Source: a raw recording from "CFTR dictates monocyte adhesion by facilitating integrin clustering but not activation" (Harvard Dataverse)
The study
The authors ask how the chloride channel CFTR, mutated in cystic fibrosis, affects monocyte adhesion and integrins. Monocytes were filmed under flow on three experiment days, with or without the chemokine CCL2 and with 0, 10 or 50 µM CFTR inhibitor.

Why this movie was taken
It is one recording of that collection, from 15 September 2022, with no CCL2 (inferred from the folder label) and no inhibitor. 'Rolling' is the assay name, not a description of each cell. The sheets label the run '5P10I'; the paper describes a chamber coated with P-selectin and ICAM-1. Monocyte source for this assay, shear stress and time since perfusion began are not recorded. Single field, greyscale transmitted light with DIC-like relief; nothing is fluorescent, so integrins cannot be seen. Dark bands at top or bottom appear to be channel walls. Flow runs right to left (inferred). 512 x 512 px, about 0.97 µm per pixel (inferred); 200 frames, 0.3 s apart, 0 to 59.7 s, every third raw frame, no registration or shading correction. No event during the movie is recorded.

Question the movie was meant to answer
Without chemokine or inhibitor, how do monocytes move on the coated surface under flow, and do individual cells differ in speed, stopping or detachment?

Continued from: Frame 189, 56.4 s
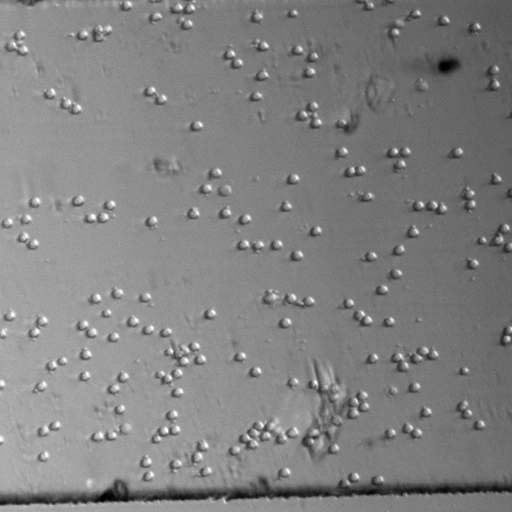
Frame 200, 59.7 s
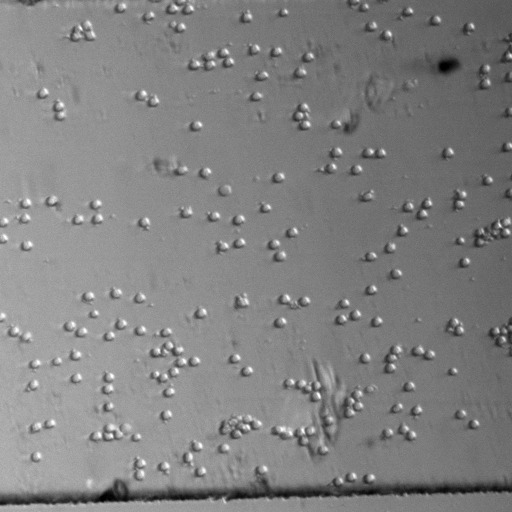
The large monocyte raft loses its spread-out form without breaking away, so its load-sharing band lasted only seconds. Its members pull into a compact clump by 58.2 s, surge about 10 µm between 58.5 and 59.1 s, then draw out along the flow and slow beside a single rolling at about 3 µm/s. Behind it, cells bunch on the lower scratch at 57.6 s and string out downstream.

In the upper channel, about three fast cells arrive between 57.9 and 58.2 s and stop beside and just beyond a slow pair, which itself keeps rolling at about 2 µm/s. The leading arrival halts about 25 µm past the pair with open wall ahead and then rolls at about 6 µm/s, favouring new wall bonds, probably P-selectin–PSGL-1, although brushing the pair may have slowed the group first. Another cluster stacks up near the inlet by 59.7 s.

The two upper-channel cells just upstream have held the same places throughout the movie. Without CCL2, then, most monocytes roll, slip and are recaptured, while a few stay put. These two are compact and slightly oval rather than spread. Whether primed β2 integrin holds them cannot be determined here.

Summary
Flow drags monocytes along a coated wall while short-lived bonds, probably PSGL-1 to P-selectin, break and re-form. Isolated cells mostly rolled at about 1–3 µm/s and stayed round; the median of cells that could be followed stayed near 2.2 µm/s in every ten-second window. Groups behaved differently. Packed clumps probably shared heavy drag across few wall contacts, so they lurched or tore away (3.3, 16.2, 24.3, 44.4, 47.7 s), reaching about 280 µm/s between 16.2 and 16.8 s. Slow neighbours caught many of them (17.1, 22.5 s). Others stopped with open wall ahead (25.5, 33.6, 41.1 s), which points to renewed wall bonds. Rafts that spread over the wall slowed, but usually for only seconds (21.6, 42.6, 58.2 s).

A minority stayed put. Two upper-channel and two mid-channel cells kept their places within about 2 µm from 0.0 to 59.7 s. Cells also changed state: one upper single rolled about 17 µm in 5 s and then nearly stopped, while a stacked upper pair crept until 37.2 s and then rolled away. New cells replaced those leaving, with no clear shift in overall behaviour.

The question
The movie answers this largely. Without CCL2 or inhibitor, monocytes mostly roll slowly, with jumps, recapture and loss, and individuals clearly differ. Of 72–97 cells followed through each ten-second window, six to nine moved slower than 0.3 µm/s, about one in ten; slow cells are easier to follow, so this is an upper estimate. Touching neighbours separate at 28.8 and 42.3 s; single cells jump and re-brake at 23.7–24.3 and 33.0–33.6 s.

Escape into bulk flow is often inferred from disappearance, because fast groups blur. Integrin activation is invisible and shear is unrecorded. In the other untreated field of that day most cells are motionless for about 16 s and then start rolling together at about 2.4 µm/s, so flow may not be constant between recordings. In one CCL2 recording 35–43% of followed cells moved slower than 0.3 µm/s and many were flattened, as expected if chemokine adds firm adhesion, but one recording each, at different cell densities, is not a test. Nothing here reports CFTR's effect.

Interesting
1. Crowding changes adhesion. Groups both brake arrivals and fail together, and a cluster tore one frame after a fast group reached it (49.2–49.5 s), so detachment may depend on local density as well as each cell's bonds. In other work, monocytes catch one another through L-selectin and PSGL-1 (PMC6527602). Confidence is high for the behaviour, moderate for shared drag. Test by diluting cells, tracking singles and groups separately, and blocking L-selectin or PSGL-1.

2. The upper single that stopped rolling near 4.8 s then crept only about 6 µm from 16.2 to 59.7 s (roughly 0.14 µm/s), with no chemokine added. In neutrophils, PSGL-1 ligation activates nearby β2 integrin within sub-seconds (PMC9692129), so partial priming is plausible; many selectin bonds would look the same. Confidence is high for the slowing, low for its cause. Test with β2 blockade and a P-selectin-only coating.

3. Long-held cells may mark sticky wall sites rather than special cells. A CCL2 recording that shows the same scratch gives little support: only one of the four fixed sites has a held cell near it there. A flat, low-relief body in mid-channel also stays for the whole movie and twice stopped passing cells (28.2, 42.6 s); it could be a spread or damaged cell. Confidence is low. Test by washing and re-perfusing the same field, mapping coating density, and adding a viability dye.

